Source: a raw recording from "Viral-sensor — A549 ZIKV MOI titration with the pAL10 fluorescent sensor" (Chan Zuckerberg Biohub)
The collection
Live A549 human lung adenocarcinoma cells carrying the fluorescent Zika-virus sensor pAL10 were filmed on a Dragonfly confocal, in one uninfected well and three wells given Zika virus at MOI 0.2, 1 or 5 (16 fields per well), as part of a viral-sensor timelapse effort.

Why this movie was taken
It is one field of the uninfected control, well 03. Left: sensor fluorescence (white, GFP readout). Right: label-free phase of the same field, one plane. From general knowledge, not the record, such sensors are anchored in the endoplasmic reticulum and move into the nucleus when cut by the viral protease. 100 frames, 30 min apart, 0 to 49.5 h after the first frame; 0.412 µm per pixel, each panel about 211 µm wide. Fluorescence is a projection that may not span the whole cell depth, shown at fixed contrast with gamma 0.7; the brightest parts can saturate. Bleaching, drift and focus are uncorrected. Fields of a well can overlap, so they are not independent replicates. Nobody chose this field for what it shows.

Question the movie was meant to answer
Without virus, where is the sensor signal in the cells, and do its distribution, its brightness or the cells themselves change over about two days?

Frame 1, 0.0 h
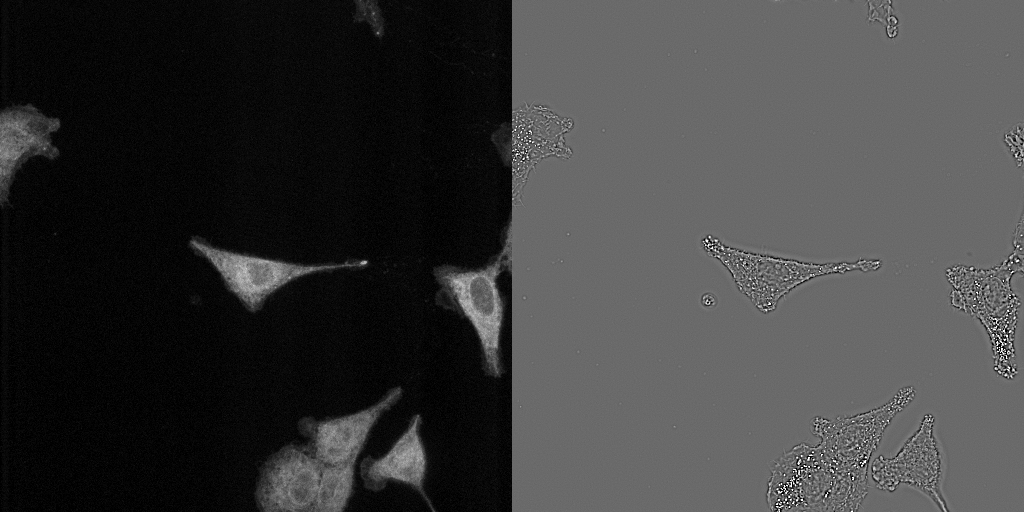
These A549 cells, a lung adenocarcinoma line that migrates and divides readily in sparse culture, carry pAL10, a GFP-based reporter for Zika virus. Sensors of this kind are usually tethered to the endoplasmic reticulum (ER), whose membranes run from the nuclear envelope out through the cytoplasm. During infection, the viral NS2B-NS3 protease works at those same membranes and would cut the tether, freeing the GFP part to enter the nucleus. This well received no virus, so it tests how stable the uncut pattern is as cells move, divide or die over two days.

At the start the sensor sits mainly in the cytoplasm, densest around the nucleus and thinner toward the cell edges, as expected for an ER-held protein. Nuclei stand out as dimmer ovals, clearest in the elongated central cell and its neighbour to the right. They are not empty: the residual signal could be cytoplasm above and below the nucleus in the projection, or a little free sensor. In the lower cluster the contrast is weaker, so nuclear exclusion already varies without virus.

The cells are sparse, attached and spread, with tapered processes and broad lobes. The central cell's thin process ends in a bright tip with faint specks beyond it, possibly membrane left behind during migration.

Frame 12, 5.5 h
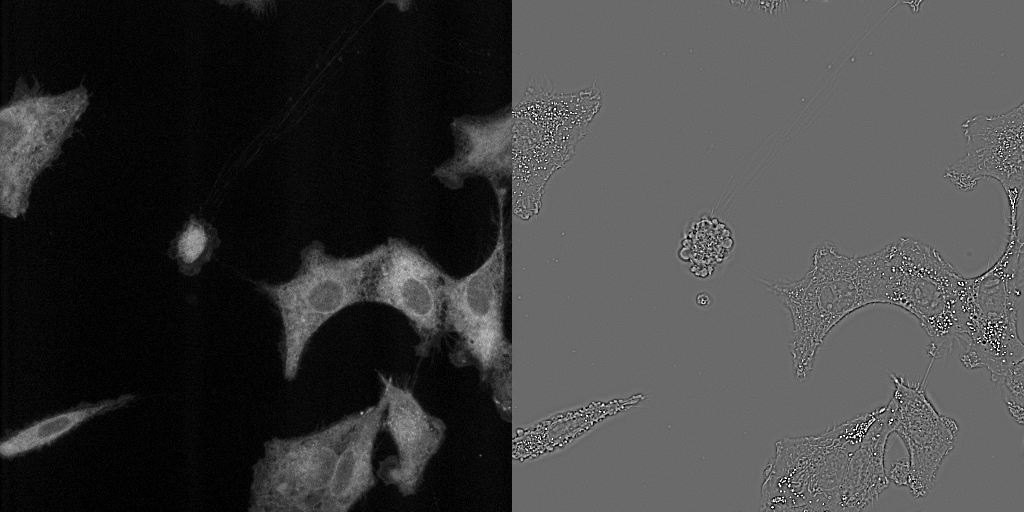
The cells are crawling, and contact with neighbours is turning scattered cells into a chain. The central cell pushed out a process that reached its neighbour by about 3.5 h; within another hour the contact had widened into a broad bridge, probably through actin-driven spreading and adhesion. Meanwhile one cell left the lower cluster, briefly compact at 3 h, then re-elongated as it moved off.

Another cell entered from the top and, between 4.5 and 5.5 h, shifted tens of micrometres and contracted into a lobed, compact body. The long fibres behind it mark its path, so its rear adhesions probably let go suddenly; mitotic rounding or early death cannot yet be excluded. Its bright centre, where no nucleus can be distinguished, probably reflects thickness and is not evidence of sensor cleavage.

In spread cells the sensor remains cytoplasmic, with dimmer nuclei and bright nuclear rims, which supports retention in the ER and the nuclear envelope continuous with it.

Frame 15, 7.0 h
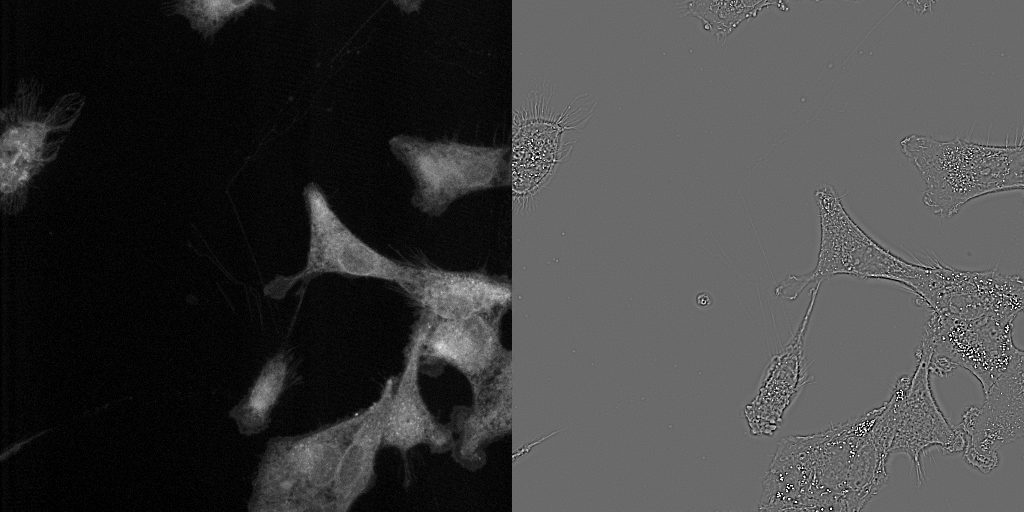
The compact cell was migrating, neither dying nor dividing. By 6.0 h it had re-elongated, with a lamella in front and retraction fibres behind, and was touching the central cell. It then turned away below that cell, its whole path since 5.5 h adding up to roughly 85 µm, leaving a bent fibre track and, at 7.0 h, a thin tether to that neighbour. Turning after contact suggests contact inhibition of locomotion, though one encounter cannot establish it.

The central cell repolarized too: it lost its lower process by 6.0 h, leaving fibres, and extended a new one upward. The chain's link to the upper-right cell broke, while a lower-cluster cell reached up and met the chain by 7.0 h. At the left edge, a spread cell abruptly retracted between 6.5 and 7.0 h, leaving radiating fibres; migration or mitotic rounding could explain this.

The sensor stays cytoplasmic. The central nucleus blurs at 6.0–6.5 h, then is clearly dim again, so its contrast probably follows cell shape or focus rather than cleavage.

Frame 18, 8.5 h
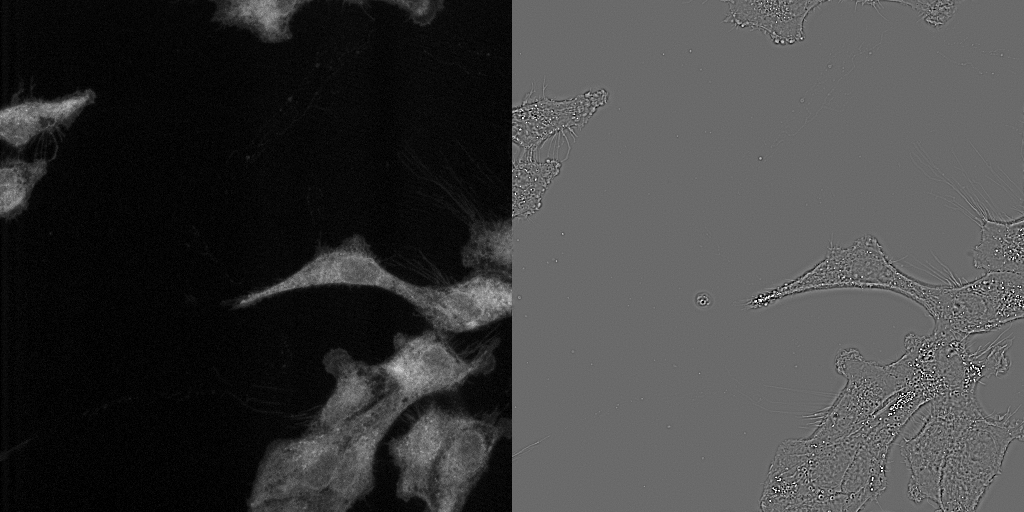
The cells keep breaking and remaking contacts, and one has probably divided. The left-edge cell that retracted by 7.0 h appears as two joined bodies at 7.5 h; by 8.5 h these are separate, spreading cells with fine fibres between them. This now favours mitotic rounding over migration, with the daughters respreading among the mother's retraction fibres, though a second cell entering across the image edge cannot be excluded.

The small migrating cell lost its tether by 7.5 h and rounded up with a knobbly, blebbing surface. At 8.0 h it reached the lower cluster, and by 8.5 h it has apparently spread against it, so its compaction was probably transient detachment during amoeboid-like movement rather than death.

The central cell withdrew its upper process, leaving fibres, and became a spindle before ruffling along its upper side. The upper-right cell moved toward the chain, trailing long fibres.

The sensor still outlines dim nuclei in spread cells. Its uniform signal in the rounded cell probably reflects thickness, since no nucleus could be distinguished there.

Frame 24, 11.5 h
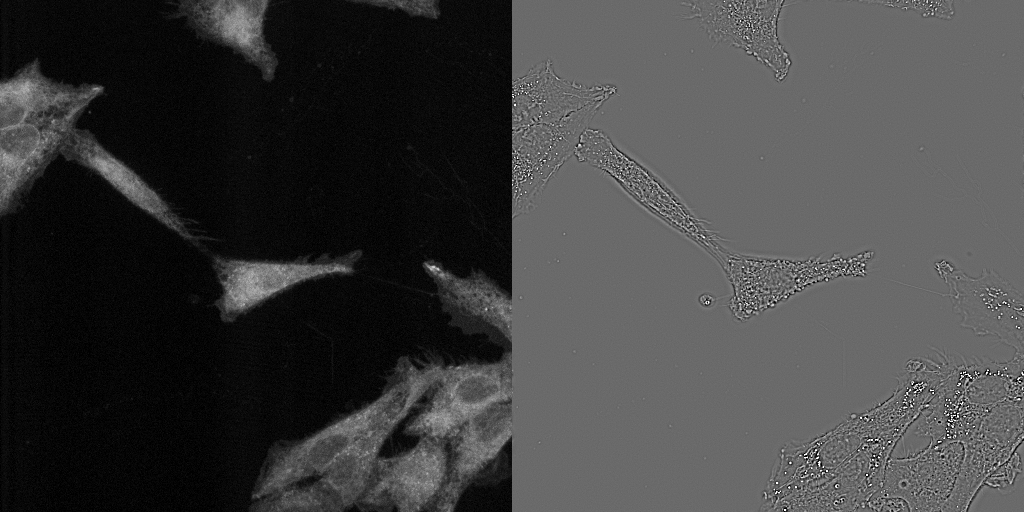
The chain comes apart as two cells migrate off it, one behind the other. The small cell stays against the cluster only briefly: by 9.5 h it is a spindle with a thin front lamella, and by 11.5 h it has covered roughly 120 µm to meet the left-edge pair. This sustained travel strengthens the case that its earlier rounding was not death.

The central cell shortens, then extends a new leftward lamella and meets the small cell's rear by 10.0 h. It follows rather than turning away, so contact does not always repel these cells. Its rear stretches into a taut tail and lets go between 10.5 and 11.0 h, leaving a thread to its former neighbour; actomyosin contraction probably overcame the remaining adhesions.

The left-edge cells, linked by a thin strand at 9.0 h, have spread together, consistent with daughters. Their nuclei, like those in the lower cluster, are dim with sensor-bright rims: movement, and probably division, leave the uncut ER pattern intact.

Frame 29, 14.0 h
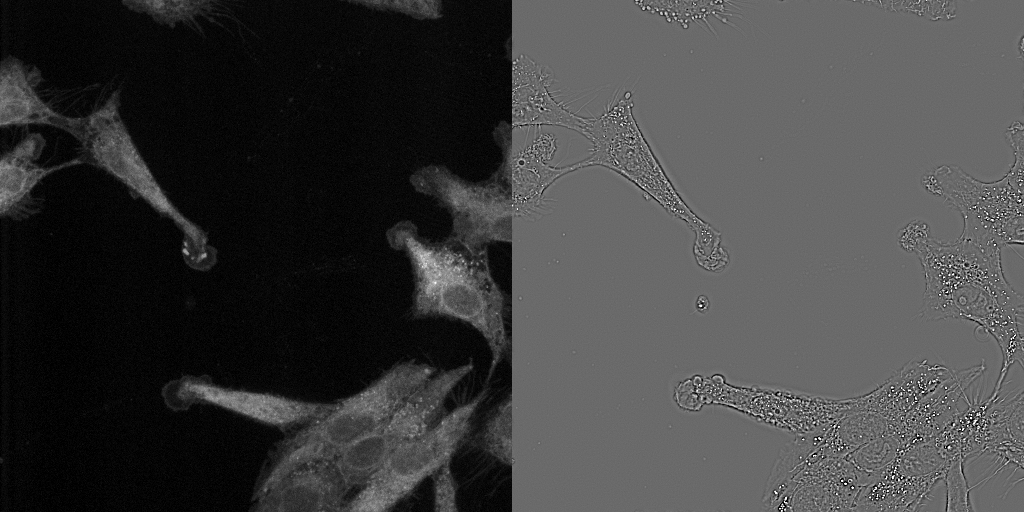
The two cells that travelled in tandem have separated, and each has since reversed direction. By 12.0 h the small cell has spread against the left-edge pair, while the central cell swings away, leaving an arc of retraction fibres and a thin tether between them. The tether parts by 12.5 h. The small cell's former tail then thickens and, by 14.0 h, bears a rounded lamella, so its old rear is probably becoming a new front. The left-edge cells draw apart as it does so, each still linked to it.

The central cell compacts, reaches the lower cluster by 13.0 h, respreads by 13.5 h and, most likely the same cell, extends a leading lamella back away from it. Such reversals probably reflect Rac-driven protrusion shifting to the opposite pole.

Bright sensor patches at process tips come and go, probably marking bunched or folded membrane. Spread cells, including the one at right, retain dim nuclei with bright rims, with no sign of sensor release.

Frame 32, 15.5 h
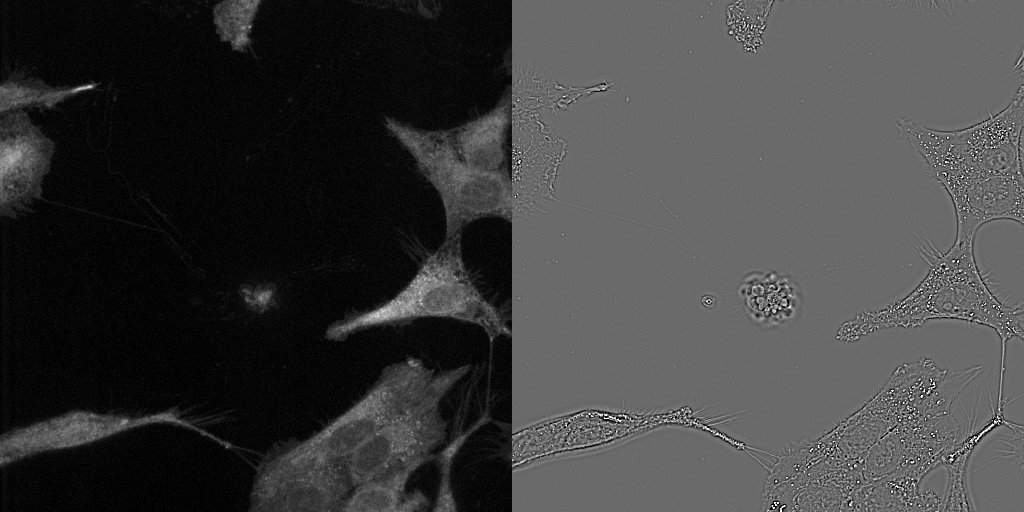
The small cell has let go of the left-edge pair: by 14.5 h its body collapses into its new front, leaving long fibres. It then shifts back along these fibres at 15.0 h and out again by 15.5 h, now rounded and blebbing. This suggests weak adhesion with residual tethers, though it may be crawling. Its sensor patch is small and dim, perhaps because the cell has lifted out of the imaged depth. It recovered from similar rounding before; early death remains possible.

The central cell migrates away from the cluster, thinning its rear to retraction fibres as its front reaches the left edge. The right cell repolarizes: its upper-left lamella is gone by 14.5 h, a lower one swells by 15.0 h and lengthens into a process by 15.5 h, while its bridge to the upper neighbour narrows.

Its sensor fills the new process, probably as ER extends into it, yet the nucleus stays dim and bright-rimmed throughout, so this redistribution follows cell shape, with no sign of cleavage.

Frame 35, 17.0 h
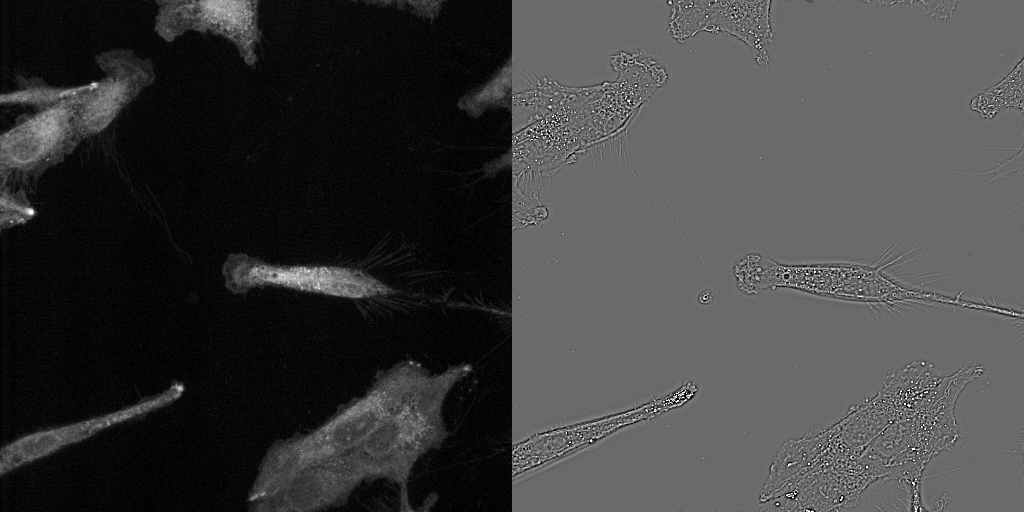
The small cell was not dying: it re-adheres and travels again. By 16.0 h the rounded, blebbing cell is gone and a spindle, almost certainly the same cell, lies about 50 µm closer to the left-edge cells with a lamella in front. The sensor again fills it, which supports lift-out from the imaged depth as the reason it looked dim. It reaches a left-edge cell by 16.5 h; by 17.0 h its rear has let go, leaving long fibres, and it has apparently spread against that neighbour.

The right cell breaks from its upper neighbours, its bridge thinning to a thread by 16.0 h and gone by 16.5 h. Its lower-left process shortens while an upper lamella grows, probably becoming the leftward front as competing protrusions resolve into one. Retraction fibres and a taut tail mark its rear. Its nucleus blurs as it compacts, then reappears faintly rimmed, giving no sign of cleavage.

The central cell's released tail recoils, then lengthens again, perhaps another reversal.

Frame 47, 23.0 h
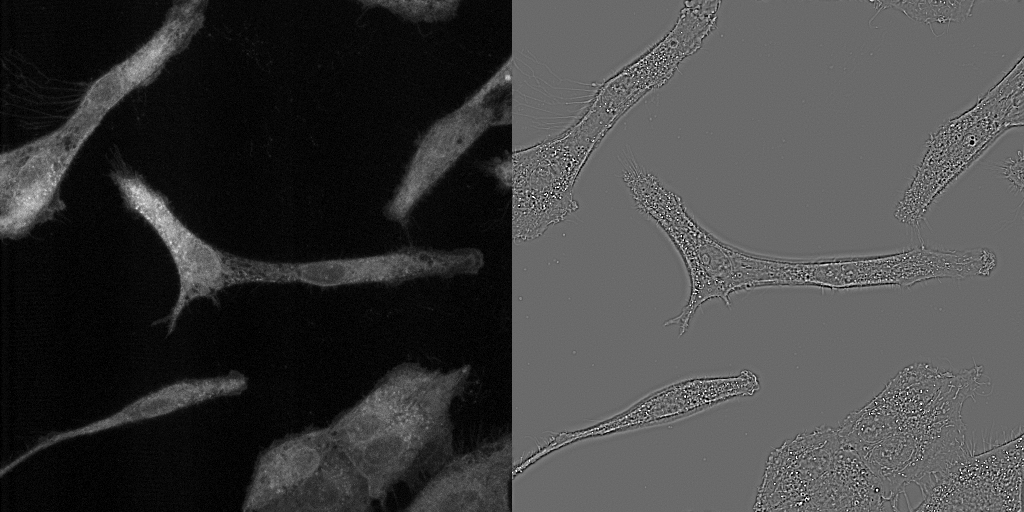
The right cell and a left-edge cell meet, slide past each other and swap sides, so contact again redirects crawling without simply repelling. By 18.0 h the right cell's leftward front touches a cell from the left-edge group; by 19.0 h it has swung a lamella downward, and its long tail is pulled in by 20.0 h. The partner thins to a tether and leaves its group, extending rightward past the brighter, granular right cell, which then reverses toward the upper left. By 23.0 h a narrowing bridge joins them, probably as opposing fronts pull. Another cell, crawling in from the upper edge, withdraws by 19.5 h, just after its lamella reaches the partner's tip at 19.0 h.

In the lower cluster one cell rounds smoothly at 19.0 h among retraction fibres. By 19.5 h two bodies joined at a narrow waist lie in its place, and by 20.0 h both bleb and respread, so it almost certainly divided. The central cell's reversal is now supported: its body re-enters with a lamella leading and a tail behind.

The sensor still fills cytoplasm and rims nuclei. Nuclear dimming is clear in the partner but weak in the right cell and one probable daughter, without the nuclear accumulation expected from cleavage.

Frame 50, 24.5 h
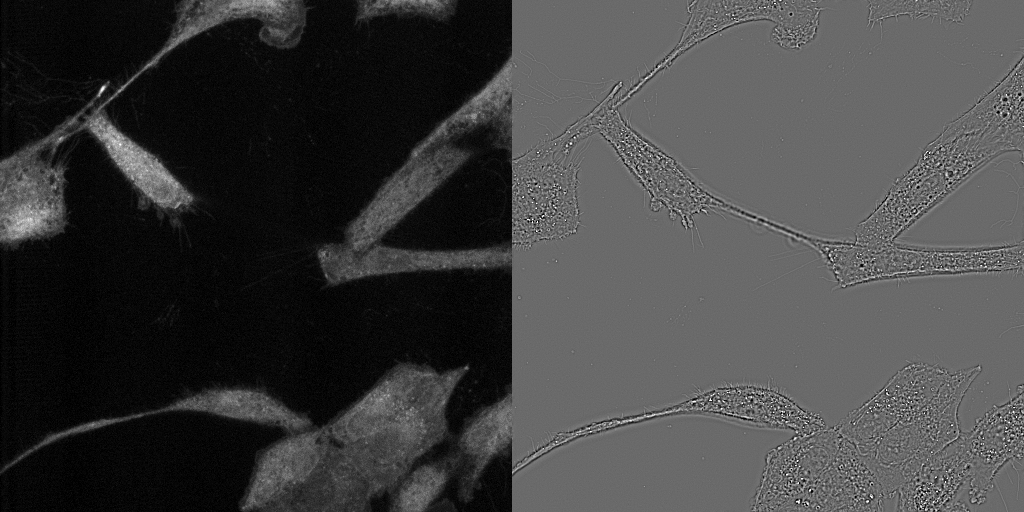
The granular right cell wins its pull against the partner by committing to one front. A broad, thin lamella fans out from its upper-left process at 23.5 h, the lower process is gone by 24.0 h, and the bridge stretches as the partner moves right. By 24.5 h the body has contracted onto the left-edge cells' bridge. A thread to the partner persists in phase but lacks visible sensor, probably because little ER remains in it or it lies outside the imaged depth.

Similar tension thins the bridge between the upper-left cells, while the upper-right cell advances onto the partner's rear. The central cell reaches the cluster.

Beside the cluster, a spread cell becomes a smooth oval at 23.5 h, two bodies joined by a narrow neck at 24.0 h, and two respreading cells by 24.5 h, making division likely.

The granular cell's nucleus is now dim and rimmed, so its weak contrast at 23.0 h probably reflected shape or focus, not sensor release.

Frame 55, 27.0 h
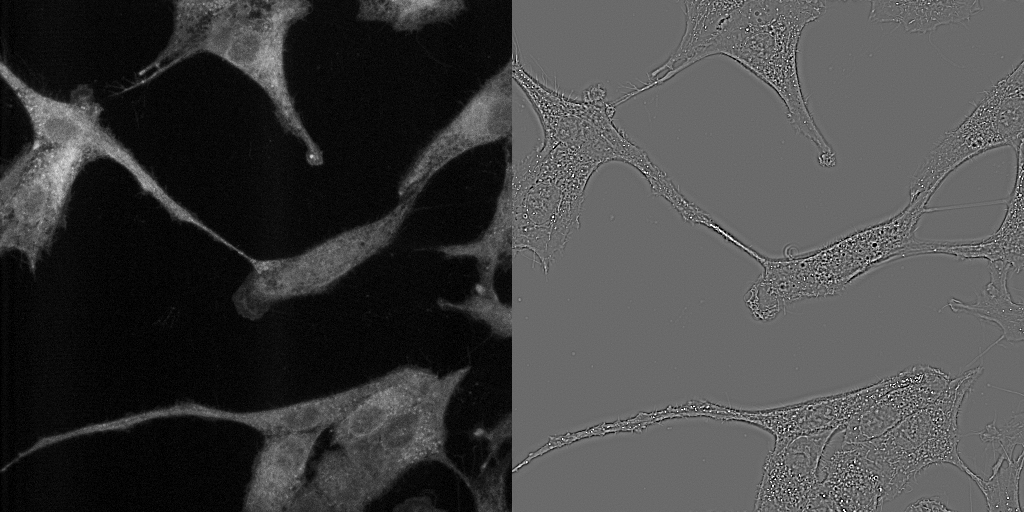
The granular cell crosses the left-edge cells' bridge and stretches, then spreads, while its rear stays attached. A lamella leads it across by 25.0 h; its rear then thins into a long tail, and sensor extends along the old thread, reaching the neighbour by 26.0 h. The thread was therefore a persistent connection that probably gained ER or came into the imaged depth. The neighbour at its far end is probably now the upper-right cell, which pushed past as the partner's arm withdrew, though their overlap makes identities uncertain.

A left-edge cell retracts at 25.0 h, leaving fibres, then respreads against the granular cell by 26.5 h. The upper cell's link thins to a sensor-poor thread while its lower lamella draws out into a long process, suggesting repolarization. The central cell wedges into the cluster. Beneath it another cluster cell thickens at 25.0 h, becomes a two-lobed, blebbing body among fibres at 25.5 h, and is two respreading cells by 26.0–26.5 h, a probable division.

As the granular cell flattens it dims, consistent with thinning. Its nucleus and several in the cluster remain dim and sensor-rimmed, supporting intact retention at midcourse.

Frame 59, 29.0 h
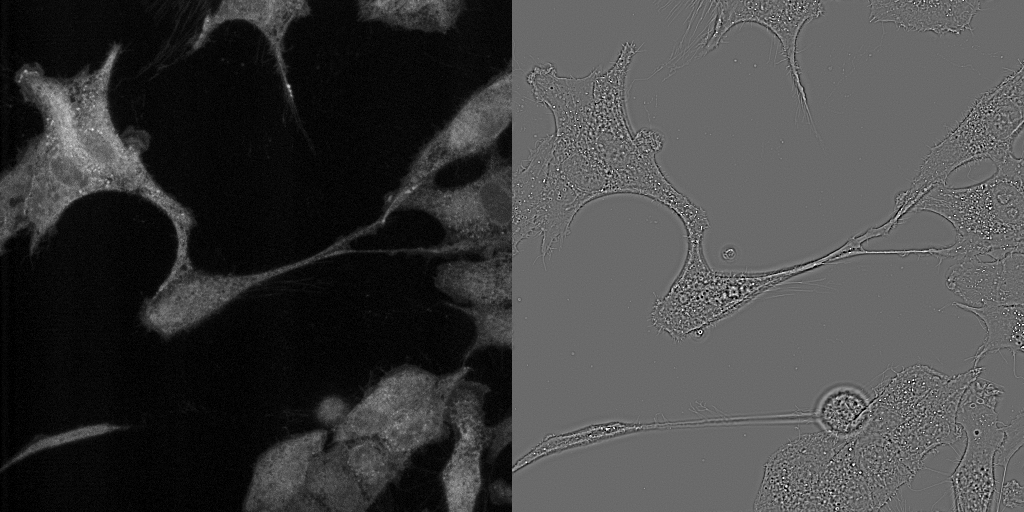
The lower cluster loses one of its long connections as a cell, probably the central one, rounds up. Until 28.0 h it stretches leftward in a continuous process; by 28.5 h its body is a compact oval, and by 29.0 h a smooth sphere joined by a thread to a sensor-filled spindle. Mitotic rounding would explain this, with the spindle as cytoplasm stranded in the tail, though detachment or a second cell at the left remains possible. Another cluster cell is spherical on radiating fibres at 28.0 h, and by 28.5 h two small, respreading cells flank its place, so it probably divided. Both spheres look dim, consistent with lift-out.

The cell linking left and right groups crawls left, joined behind by two strands, one of them probably an arm of a right-group cell. Its once-taut link to the granular cell thickens and bends, so tension there probably eased. The upper cell retreats upward, leaving fibres, and its lower process has become a trailing tail.

The left group's nuclei remain dim. The crawling cell's nucleus is indistinct, but without nuclear accumulation.

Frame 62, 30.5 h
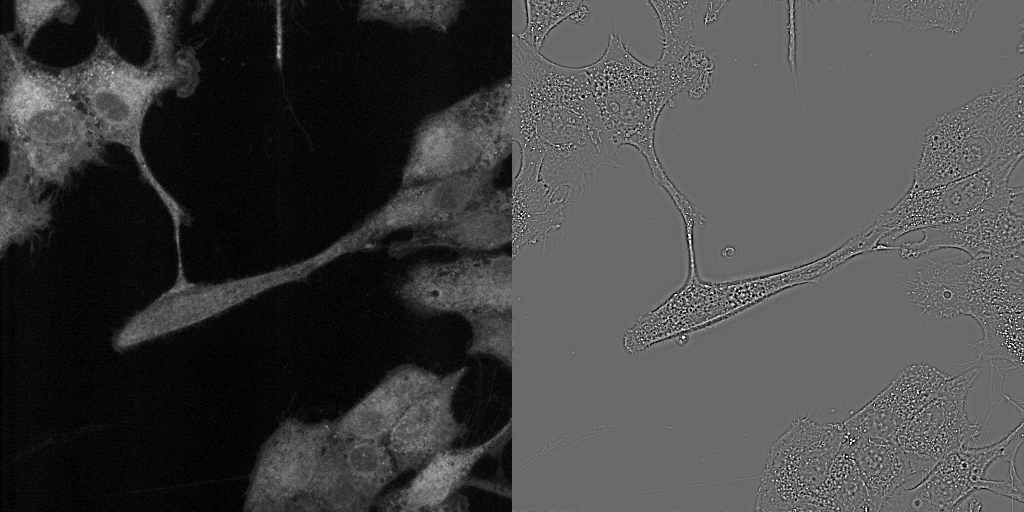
The rounded cell beside the lower cluster is carried away from it. Its sphere moves about 70 µm along its thread to the sensor-filled spindle by 29.5 h; both are gone by 30.0 h, leaving faint fibres, having probably left past the image edge. The spindle was thus probably the cell's anchored front, toward which the detached body was drawn by cortical tension. Detachment alone can round an interphase cell in a way that resembles mitotic rounding (PMC10165398), so mitosis is no longer needed to explain the sphere, though no outcome is seen that would exclude it.

The cell linking the two groups keeps pushing its blunt front left. One of the two strands behind it lets go and shortens to a stub on the right group, while a right-group cell broadens along the other. Its link to the granular cell thins again to a straight strand as the two pull apart, so the earlier slack was temporary. The left group opens a ruffling lamella by 30.5 h, and the upper cell withdraws except for a thin tail.

Left-group nuclei stay dim with sensor-bright rims through this stretching, as do several in the cluster. The crawling cell's nucleus remains indistinct, without nuclear accumulation.

